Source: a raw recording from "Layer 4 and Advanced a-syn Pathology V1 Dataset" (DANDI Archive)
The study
Alpha-synuclein preformed fibrils, which seed Lewy-like aggregates, were injected into mouse primary visual cortex (V1), and neuronal calcium was imaged there in living mice: layer 4 at 3-6 months after injection, and another mouse line at an advanced stage of pathology.

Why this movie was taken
It is one of many runs collected to follow V1 activity over time after injection; it was not chosen for what it shows. Live Scnn1a-Cre:GCaMP8s mouse 1159, 4 months after injection; the file does not say whether it received fibrils or was a control. Two-photon imaging of GCaMP8s, targeted mainly to layer 4 excitatory neurons; it brightens when they fire and does not label aggregates. Left: fluorescence at fixed contrast. Right: the same field as dF/F against each pixel's 30th percentile in the clip, black 0% to white +57%; fine speckle is noise, embossed edges are tissue motion. The run is labelled DG, read as drifting gratings; stimulus times are not stored. The clip is 59.6 s, 150 frames, an excerpt (raw frames 409-1008 of 1500, 10 Hz), 4 averaged per frame (0.4 s), so fast events are blurred. Rigidly aligned and smoothed; bleaching not corrected. Scale not recorded.

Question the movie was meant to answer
Do labelled neurons change in brightness during the visual stimulation run, and if so which, when, and separately or together?

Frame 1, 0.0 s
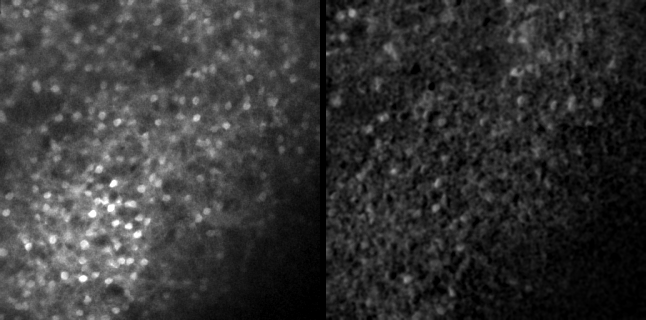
These are layer 4 excitatory neurons in the visual cortex of a live mouse, packed as small round somata in a hazy neuropil of dendrites and axons. Layer 4 is the main cortical target of visual input from the thalamus. When a cell spikes, calcium enters through voltage-gated channels and binds GCaMP8s, which brightens and then fades as calcium is buffered and pumped out. In mouse V1, many such neurons prefer particular grating orientations or directions, so successive gratings should recruit different subsets. The run asks whether that recruitment occurs here, four months into a fibril study, though this animal's treatment is unknown.

At this moment the population is mostly near its own baseline: dF/F is low across the field, with only scattered soma-sized spots modestly raised, mainly in the upper half, and no shared surge. The brightest somata, clustered at lower left, barely stand out in dF/F, so their brightness probably reflects more indicator, higher resting calcium or better focus rather than a current response. Dark gaps among the cells are probably blood vessels or their shadows, while the dim lower-right corner yields too little signal to call its neurons silent. One frame cannot tell whether the raised cells are rising, decaying or driven by a grating.

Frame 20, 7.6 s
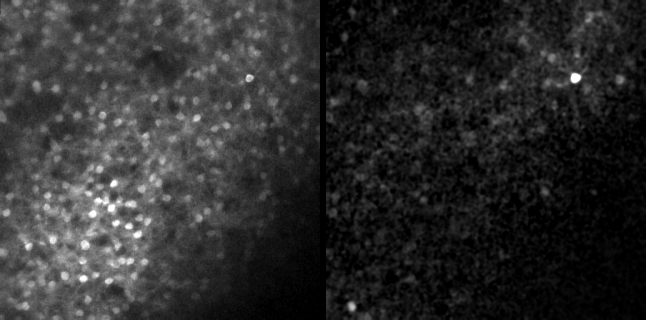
Activity arrives in separate episodes. A soma near the top edge on the left is up from 0.8 to about 4.4 s, an early transient of several seconds. Around 4.0 s, several somata and the surrounding neuropil in the upper-right region brighten together, then largely fade by 5.2 s. Such a local rise probably reflects shared input reaching neighbouring dendrites and axons, perhaps from a grating, though tissue was shifting at about that time. A diffuse rise at 6.4 s, about 13% over the field and greatest at lower left, lacks movement edges and could be neuropil activity or a small focus change. The field-wide dip at 1.2 s is not evidence of silencing; embossed edges at 2.4 s point to movement.

Now one upper-right neuron dominates. At or below baseline through 6.8 s, it lights up as a ring at 7.2 s, as expected for calcium-bound GCaMP8s in cytoplasm around a nucleus, and exceeds the +57% ceiling by 7.6 s, probably with a burst of spikes. Thin processes glow around the soma at 7.6 s, probably its dendrites filling with calcium. A lower-left soma, also raised at 0.8–2.8 s, was up again at 6.8–7.2 s and is now fading. So these cells can fire apart from the population, but what drives them remains unknown.

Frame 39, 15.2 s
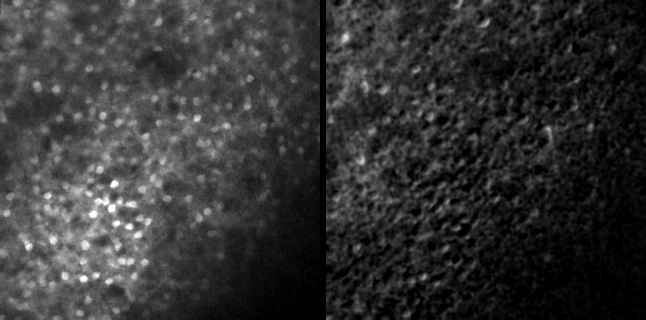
Firing moves among small, overlapping sets of neurons instead of spreading through the population. An upper-left neuron beside a dark, probably vascular, gap rises from 8.0 s and peaks at 8.4 s, while the upper-right neuron is still strong. The upper-right cell leaves the ceiling after 8.0 s, is down to about +25% by 9.2 s as its burst ends and calcium is cleared, and then lingers near that level until about 11 s; the active lower-left soma fades too. The upper-left neuron stays high through 11.2 s, then weakens to 12.8–14.0 s. GCaMP8s usually decays within about a second after brief firing, so this cell probably kept spiking or fired repeated bursts. Its immediate neighbour rises more weakly at 10.0–11.2 s, perhaps through shared input. Two other somata farther inward are up at 12.0 s amid local neuropil and again, more strongly, at 13.6 s.

Different orientation preferences could produce this turnover, but so could spontaneous activity; without stimulus times they cannot be separated. At 15.2 s, paired bright and dark cell edges across the field indicate brain movement, so the apparent widespread change is not evidence of synchronous firing.

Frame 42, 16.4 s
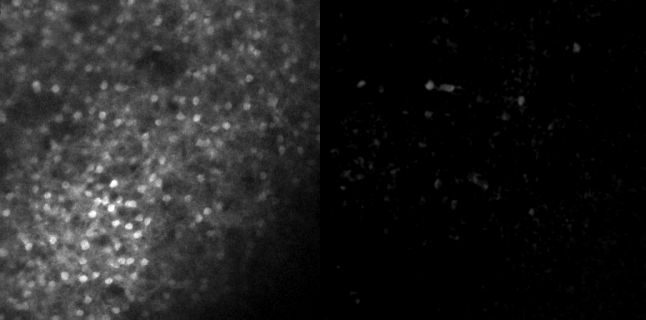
A few layer 4 neurons become active as the tissue settles, again without recruiting the population. The embossed edges have largely gone by 15.6 s, confirming that the widespread pattern at 15.2 s was movement. A soma near the upper-left edge stays raised through 15.6 s, then fades. The upper of the two inward somata seen at 13.6 s rises again at 16.0 s and remains up at 16.4 s, probably after another short run of spikes. At least two upper-right somata are also modestly raised at 16.0 s, within a faint neuropil haze that could reflect shared local input.

By 16.4 s most of the field has dropped below baseline while these cells stay visible. Cells and haze dim together by 8–9% with the cell outlines unchanged, so there is no clear change of focal plane. A shared fall in diffuse neuropil fluorescence, or less light reaching or leaving this plane, would fit; it is too uniform to single out any silenced cells. An elongated patch beside the inward soma could be an active process or neighbour. Whether a grating drove this small group cannot be determined.

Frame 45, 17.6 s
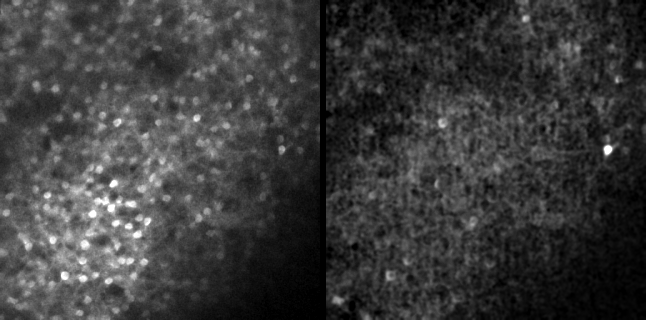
A new small set of neurons is recruited while the earlier one goes quiet. The somata active at 16.4 s have mostly faded by 16.8 s. A neuron near the right edge is then moderately raised at 17.2 s and above the +57% ceiling by 17.6 s, a steep climb that probably reports a burst of spikes with calcium entering faster than it is cleared. Several widely separated somata join more weakly by 17.6 s: one in the upper left, distinct from the inward cell seen earlier, one at the top, and two at lower left that were already faintly up at 17.2 s. Shared drive, such as a new grating, could recruit such scattered cells, but so could spontaneous activity.

The surrounding tissue also recovers from below baseline, first in the lower field and then almost everywhere, to roughly 10% above its usual level. Somata and haze rise together, with no movement edges, so shared neuropil activity is a reasonable reading, although a change in depth or in light through the tissue remains possible. It cannot be read as every neuron firing, and it may inflate the weaker somatic signals.

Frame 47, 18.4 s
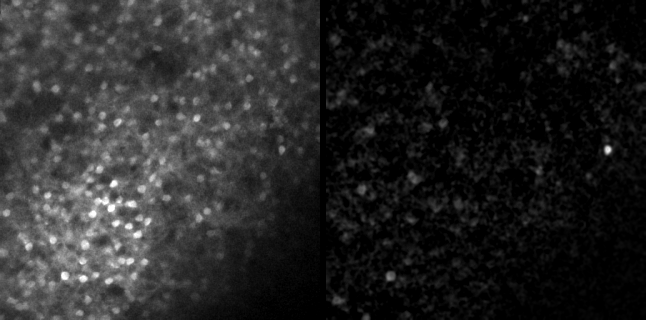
The right-edge neuron remains the strongest cell while most of its surroundings go quiet, but its calcium is already falling. Raw fluorescence, which is not clipped here, is nearly level from 17.6 to 18.0 s at about +90–100% and drops to about +57% by 18.4 s. The cell therefore probably kept spiking until about 18.0 s and then slowed or stopped, leaving calcium to be cleared. A lower-left soma also stays moderately raised, whereas the top neuron and the upper-left one fade, so cells that rose at about the same time do not share one time course. Two neurons on the left, little raised at 17.6 s, are weakly up at 18.0 and 18.4 s, perhaps a further small recruitment.

The general haze falls to or slightly below baseline by 18.4 s, so the rise before it lasted under a second. A passing neuropil response could explain that, as could a brief change in depth. The fall does not by itself show inhibition, and the sustained cells cannot be tied to a grating.

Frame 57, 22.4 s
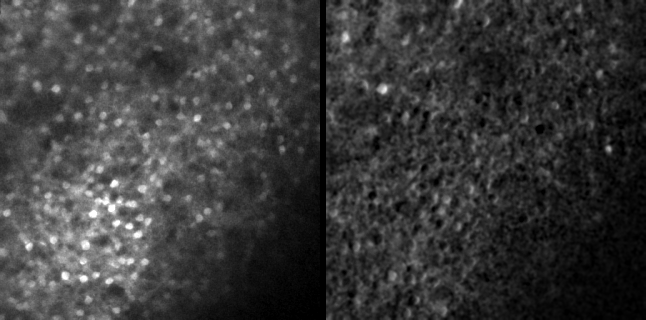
A new pair of layer 4 neurons is briefly recruited before brain movement obscures the population. By 19.2 s, an upper-left soma beside the dark gap, the weaker neighbour of the neuron that fired for seconds from 8 s, and another farther inward, only faintly raised at 18.4 s, brighten amid local haze that could be shared neuropil input. The neuron that dominated earlier does not clearly join, so the two neighbours can be recruited separately. Both cells of the new pair have weakened by 19.6 s, when a third, more central soma rises, so recruitment is staggered. The right-edge neuron has fallen to a moderate level, as expected if its firing slows and calcium is cleared.

From 20.4 to 21.6 s, nearly the whole field drops about 10% below its usual level with edge-like streaks. The streaks show tissue displacement; the uniform loss does not single out silenced cells. A lower-left soma still stands out at 21.2–21.6 s, so it was probably active. At 22.4 s the field rebounds with embossed edges, so its general rise is weak evidence of synchronous firing. The same neighbour soma exceeds that background strongly, suggesting renewed firing, though movement may inflate it; the right-edge cell remains weakly raised.

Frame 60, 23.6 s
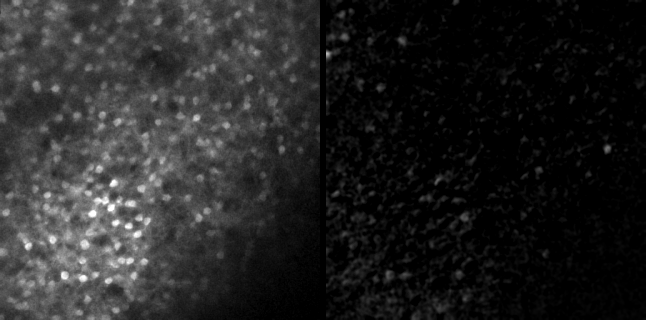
A few layer 4 neurons stay above a population that is apparently dimming, and the dimming does not pick out particular neurons. The tissue falls below baseline on the right by 22.8 s, then across most of the upper and central field by 23.6 s, with the lower left least affected. Edge-like streaks show that the cortex moved, but sideways movement alone would not darken whole regions. A tilt, a depth change or a receding neuropil response could each contribute.

The upper-left neighbour soma beside the dark gap fades steadily from its 22.4 s peak, consistent with calcium clearance after firing, though the background loss may exaggerate the fall. A neuron nearer the upper-left corner stays up through 23.2 s, then weakens, while another farther inward is clear at 23.2 s and weaker at 23.6 s, probably newly active. The right-edge neuron nearly disappears at 22.8 s but stands out modestly again by 23.6 s; renewed spiking or changing focus could explain that. A central-lower soma brightens only briefly at 23.2 s, too uncertain to call firing.

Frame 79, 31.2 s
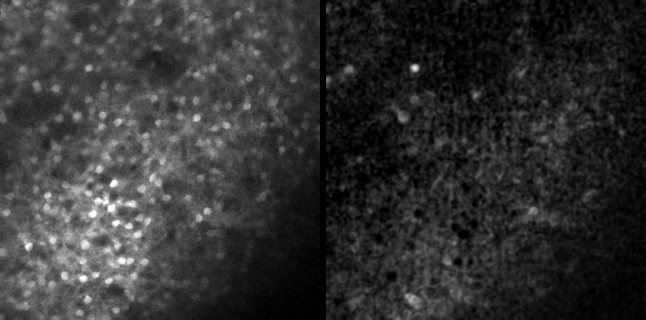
Recruitment again passes through small sets of layer 4 neurons. At 24.0 s several upper-right somata and both neighbours beside the left dark gap are up, though movement edges are present. A mid-left soma is up from 24.4–24.8 s and stays high through 27.6 s, probably through sustained or repeated firing, then fades by 30.0 s. A top-edge neuron jumps to near the ceiling at 25.2 s and remains strong at 27.2 s, when several upper-left cells and local neuropil join, suggesting shared input. By 28.8 s these have mostly faded and a few right-sided somata are raised.

At 29.2 s an upper-left neuron leaps from baseline past the ceiling, more than doubling its raw fluorescence. The whole field brightens in the same 0.4 s with strong embossed edges, so movement accompanies that onset. But the neuron stays at the ceiling through 30.0 s, almost alone, after the field has fallen below baseline; it probably fired a strong burst, and by 31.2 s it is declining. Neuropil rises again at 31.2 s, yet several normally bright lower-left somata drop below baseline. Focus moving off their centres is likelier than selective inhibition, so the rise is not clear population firing.

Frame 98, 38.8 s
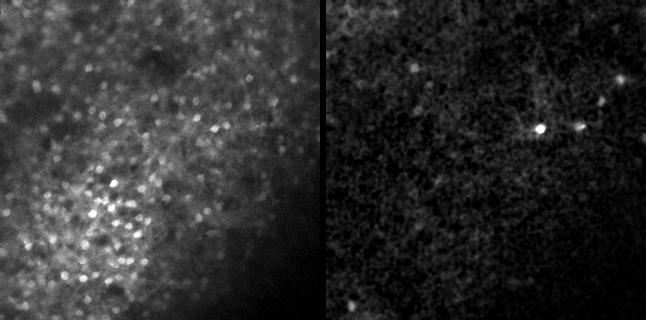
A small group of neurons in the right-hand part of the field is recruited, partly subsides and is recruited again, the clearest recurring set so far. One soma is near the +57% ceiling at 33.2–33.6 s, with a neighbour farther right briefly up at 33.2 s and another weakly up. By 35.2 s the first soma is back near baseline, but those two, plus one between them, are raised. At 38.4 s all four rise within the same 0.4 s step, the first to the ceiling and visibly brighter in raw fluorescence, and all remain up at 38.8 s. Its complete fall between peaks suggests two separate spike bursts. The group probably shares some input, such as a similar preferred grating, but spontaneous firing is equally possible. Its members join together on the second occasion and unevenly on the first, so they are coupled loosely rather than in lockstep.

Movement edges at 32.0 and 33.2 s and streaks at 36.4–37.6 s make weaker somatic rises there unreliable. The field is dimmest at 33.6 s, about 17% down, while active cells persist; a depth shift may contribute. The upper-left neuron decays after 31.2 s and is modestly raised again at 38.8 s. The dark lower-left somata have mostly recovered, supporting a focus change rather than inhibition.

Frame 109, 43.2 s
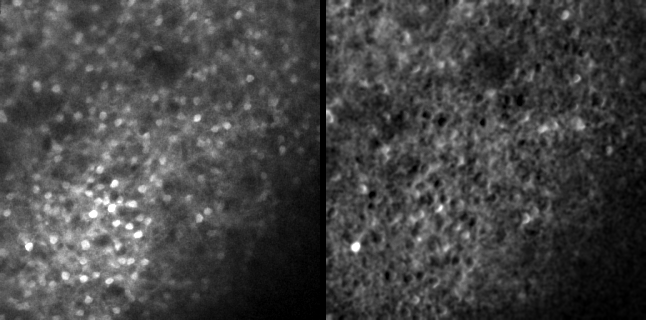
The recurring right-hand group disbands while firing moves to other layer 4 neurons. Its strongest cell stays near the ceiling through 39.6 s, then dims steadily to a faint signal by 41.6 s, consistent with spiking ending and calcium being cleared. A companion farther right remains modestly raised into 42.4 s, so the group shares recruitment but not one time course. A neuron at the right margin of the dense lower-left cluster is bright by 40.4 s and decays over the next two seconds; a mid-left soma peaks with it but fades faster. A top-edge neuron and one near the right edge rise by 41.6 s and weaken by 42.4 s.

By 43.2 s a lower-left neuron, unremarkable at 42.4 s, exceeds the ceiling and is brighter in raw fluorescence too, probably reporting a new burst. The rise around it, about 14% across the field, is harder to read. Embossed edges show that the cortex moved, but sideways movement cannot brighten the whole field, so a depth change or a brief surge of neuropil calcium must contribute. It is not evidence that every neuron fired. The milder dimming at 40.4–40.8 s leaves cell outlines unchanged and could be quieter neuropil.

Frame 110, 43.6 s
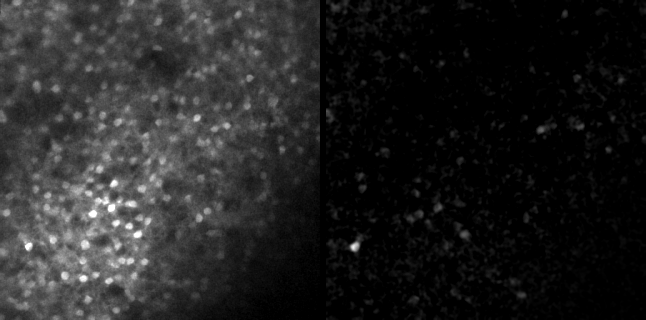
The lower-left neuron keeps much of its calcium while the rise around it collapses, which supports the earlier reading that it fired a burst. Its signal drops from the ceiling to about +41% at 43.6 s, yet it stands as far above its surroundings as before and remains bright in raw fluorescence. One 0.4 s step is too short to tell continued spiking from slow GCaMP8s decay.

Nearly all the surrounding tissue falls to or below baseline in that step, and the embossed edges disappear. The fall, from about 14% above to 6% below the usual level, is broad and leaves cell outlines intact, so whatever raised the field at 43.2 s has ended, whether a depth change or a neuropil surge. No particular neurons are singled out as silenced.

Against this dark background, one soma of the right-hand region, a neighbour farther right and a few cells in and near the lower-left cluster stay weakly raised. They are probably modestly active. Most were already hidden in the 43.2 s movement pattern, so their onset, and any link to a grating, cannot be established.

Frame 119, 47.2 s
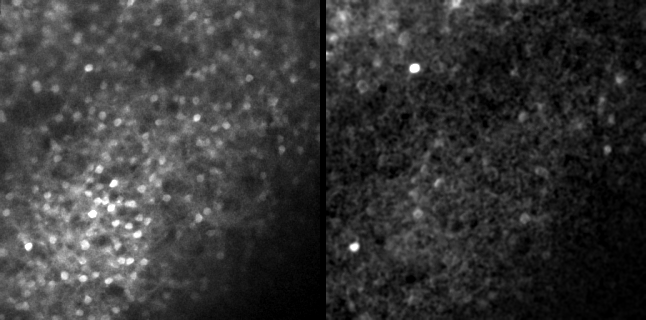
Two widely separated layer 4 neurons fire strongly over the same interval while most others stay near baseline. The lower-left neuron dims through 44.0 and 44.8 s as calcium clears, then is back above the +57% ceiling by 45.6 s. This probably reports a second burst, although the sub-baseline tissue around it means a depth shift may have exaggerated the dip. An upper-left neuron, inconspicuous at 44.8 s, also exceeds the ceiling by 45.6 s and brightens clearly in raw fluorescence. Both remain high at 47.2 s, so repeated or sustained spiking is likelier than one brief burst. A shared grating preference could pair such distant cells, but so could coincidence.

Weaker recruitment is shorter. Right-hand neuropil and somata rise at 44.0 s and subside by 44.8 s, while a few cells near the lower-left edge are up at 45.6 s and fade by 47.2 s. Streaks at 46.0–46.4 s indicate movement, so the diffuse rise at 47.2 s, strongest toward the upper-left corner, could be neuropil activity or refocusing.

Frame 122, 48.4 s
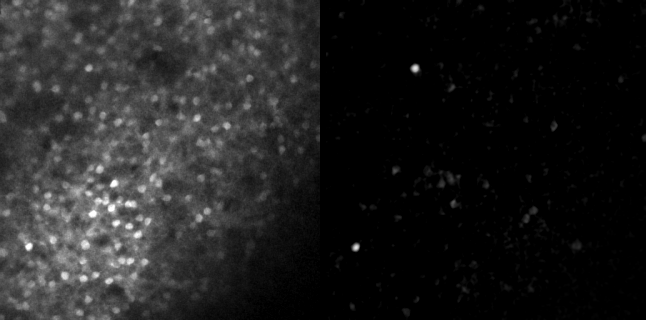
The two distant neurons stay far brighter than the tissue around them as it goes dark, so their signal is their own and not part of a field-wide fluctuation. Both look clipped or nearly so through 48.0 s, but the upper-left cell's raw fluorescence shows that its calcium is already falling: about +104% at 47.6 s, +70% at 48.0 s and +52% at 48.4 s, after a peak near +130% at 46.4 s. It therefore held high calcium for about two seconds and is now clearing it. That favours prolonged or repeated spiking over one brief burst and fits a shared drive, such as a grating both prefer, though coincidence remains possible. At 47.6 s a faint curved process appears beside the lower-left soma, perhaps its dendrite filling with calcium.

The neuropil haze shifts to the lower and central field at 47.6 s, thins by 48.0 s, and nearly everything is below baseline by 48.4 s. Cells and haze lose a similar 8–9%, much less than the fall in the pair, so the general loss explains little of their dimming; quieter neuropil and a small depth change are both possible. Weakly raised central somata fade with the haze; the small irregular patches left at 48.4 s are too faint to call firing.

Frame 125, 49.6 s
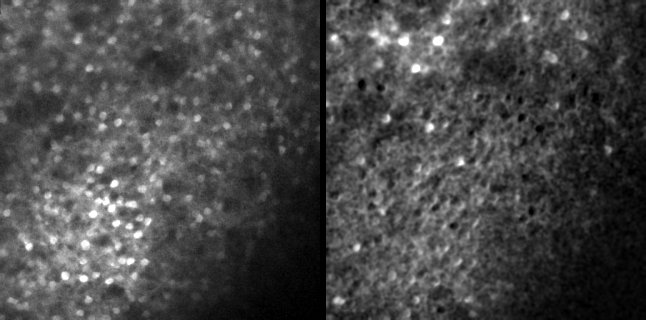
The long-firing pair winds down, and a local group in the upper left probably takes over. The lower-left neuron fades quickly, weak at 48.8 s and almost gone by 49.2 s, while the upper-left one declines more slowly and is still modestly raised at 49.2 s. Their firing therefore overlapped but did not end in step.

By 49.6 s two somata near the top edge, at baseline one step before, exceed the +57% ceiling and the upper-left neuron is bright again, within the strongest neuropil rise of the field. This resembles the local recruitment at 27.2 s and fits shared input, perhaps a new grating. A central soma and one at top right rise too.

Nearly all the tissue brightens in the same 0.4 s step, by about 16%, the largest rise so far, with dark soma-sized spots and embossed edges. The edges show that the cortex moved abruptly, but sideways movement alone would not brighten the whole field; a depth change, a neuropil surge or both must add to it. The general rise is thus not clear synchronous firing of the neurons. It may inflate the apparent somatic rebounds, including the lower-left neuron's weak return, so new spiking remains provisional.

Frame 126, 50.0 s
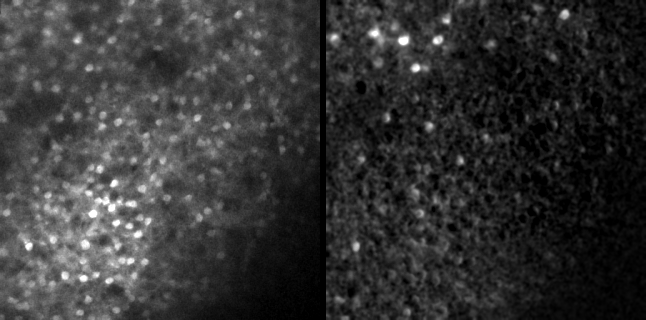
The upper-left neurons keep their calcium high after the general rise collapses, which strengthens the provisional reading that a local group was firing. One top-edge soma stays above the +57% ceiling and the upper-left neuron remains close to it. The other top-edge soma dims slightly, showing a brighter rim as expected for cytoplasmic GCaMP8s around a nucleus. A fourth cell nearer the corner, blurred into bright haze at 49.6 s, now stands out as a distinct soma. Shared input could recruit such neighbours together, but their proximity does not show that a grating did.

The general rise shrinks from about 16% to 5% in this 0.4 s step, with the right side lowest, while the tissue stays slightly displaced and some embossing remains. The surge was therefore brief, but its source, neuropil calcium or a depth change, is not settled by its fall. Two more central somata weaken with the background and remain uncertain, whereas a top-right soma and the lower-left neuron stand out clearly, probably reflecting modest activity of their own.

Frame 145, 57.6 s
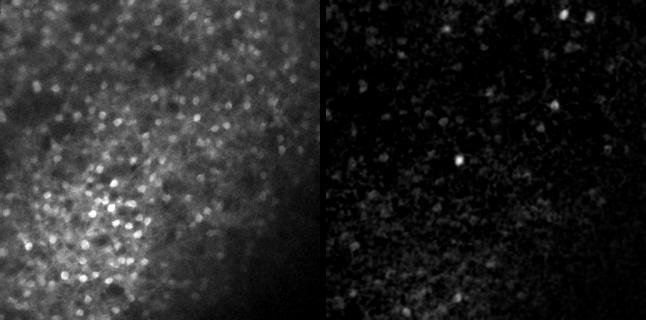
One central layer 4 neuron fires for seconds while other small groups come and go around it. After a weak rise at 49.6–50.0 s that fades, it leaps at 51.2 s and reaches the +57% ceiling at 51.6 s, doubling its raw fluorescence. It stays at or near the ceiling through 55.2 s, sags to about +31% by 56.8–57.2 s and is strong again at 57.6 s. High calcium for some four seconds far outlasts usual GCaMP8s decay, so repeated or sustained spiking is likely; slow calcium clearance is a less likely alternative.

The upper-left group flares again at 51.2–51.6 s, mostly fades by 52.4 s and partly returns at 53.6 s. Two neighbouring top-right neurons recur together, but at 55.2 s only one is strongly raised, so shared input does not lock their firing. A neuron in the lower-left cluster is near the ceiling at 54.4–54.8 s, as an upper one climbs. A soma beside the left dark gap joins at 54.8–56.4 s, then several right-central cells, including the strongest of the earlier right-hand group, at 56.4 s; most weaken by 57.6 s.

Field-wide rises at 51.6 and 56.0 s, the latter with movement edges, and losses at 52.4 and 56.8–57.2 s dim or brighten cells and haze together. They do not mark particular neurons, and without stimulus times gratings cannot be assigned.

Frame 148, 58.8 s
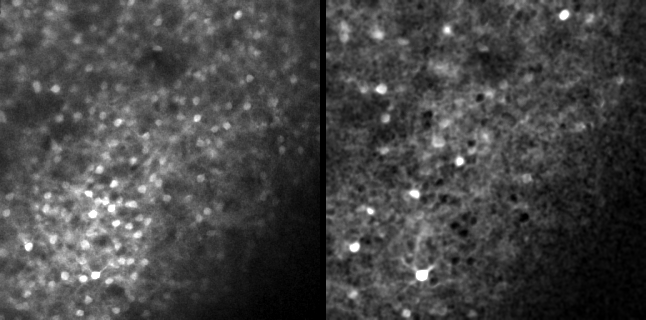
A scattered set of layer 4 neurons is recruited within about 0.8 s, the broadest recruitment so far, while the central neuron keeps firing. By 58.4 s, cells in the upper left, near the top, at mid-left and in the lower-left cluster brighten together, and several hold or climb at 58.8 s. A lower-left neuron exceeds the +57% ceiling, and its fine processes light up with the soma, also in raw fluorescence. This probably reports a strong burst with calcium entering its dendrites, although refocusing could have revealed them. Another soma, just above the central neuron, peaks at 58.4 s and has lost more than half of its excess over the surrounding haze 0.4 s later, as a brief burst would; GCaMP8s responses can halve within a few tenths of a second (in fly neurons about 0.2 s, PMC10060165). Of the top-right pair, one stays bright while its partner rises only modestly, again not in lockstep.

Streaks at 58.0 s indicate movement. The field then rises by about 15% at 58.8 s, with dark soma-sized spots, as the image structure departs from its usual pattern, so a depth change probably contributes, perhaps with neuropil activity. The general rise is not clear population firing. A new grating could explain the scattered recruitment, but spontaneous activity remains possible.

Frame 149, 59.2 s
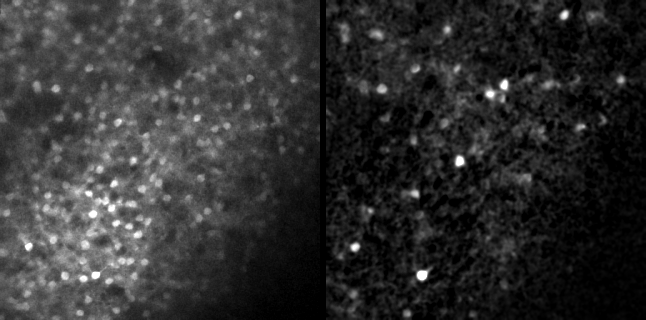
The strongest layer 4 neurons keep their calcium high as the general rise collapses, so their activity stands apart from it. The lower-left neuron and the central one remain at the +57% ceiling, and one top-right soma stays bright. Other cells recruited around 58.4 s, at mid-left, upper left and within the lower-left cluster, weaken to differing degrees. The lower-left neuron's processes largely vanish, leaving one short stub. Thin dendrites can clear calcium faster than a soma, but most tissue falls to or below baseline in the same 0.4 s, so they probably slipped out of focus.

Two neighbouring neurons right of centre in the upper field brighten strongly against this loss, one only weakly raised before, with smaller rises near the right edge and upper left. The pair probably began firing, perhaps through shared input, though refocusing could contribute. As the clip ends, activity still passes among single cells and small overlapping groups, with no convincing population-wide firing and no stimulus times to link it to gratings.

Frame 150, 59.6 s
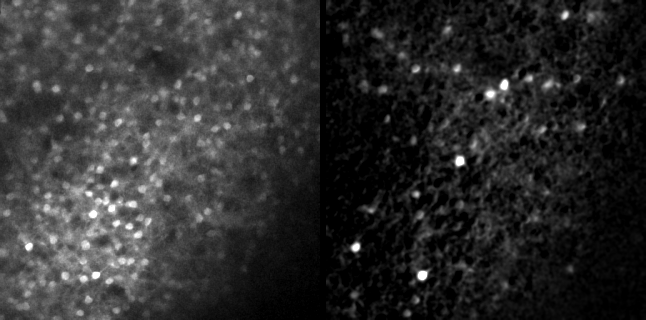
The neurons that were firing most strongly stay active as the clip ends. The right-of-centre pair remains near the +57% ceiling for a second step, although the surrounding tissue has changed again. This favours real firing over refocusing, though 0.4 s cannot separate continued spiking from GCaMP8s decay. The central neuron and two lower-left somata also stay high. A few cells just right of the pair are weakly raised, possibly through shared input.

Upper-left somata fade unevenly: one beside the left dark gap drops clearly, another farther inward holds, and a third brightens slightly. The left side sinks mostly below baseline with streaked edges, so tissue movement probably exaggerates these losses and may have hidden the lower-left neuron's last process stub.

Over this minute, labelled neurons clearly changed brightness, singly or in small overlapping groups, without convincing population-wide firing. Neither grating responses nor an effect of fibrils can be judged from this clip.

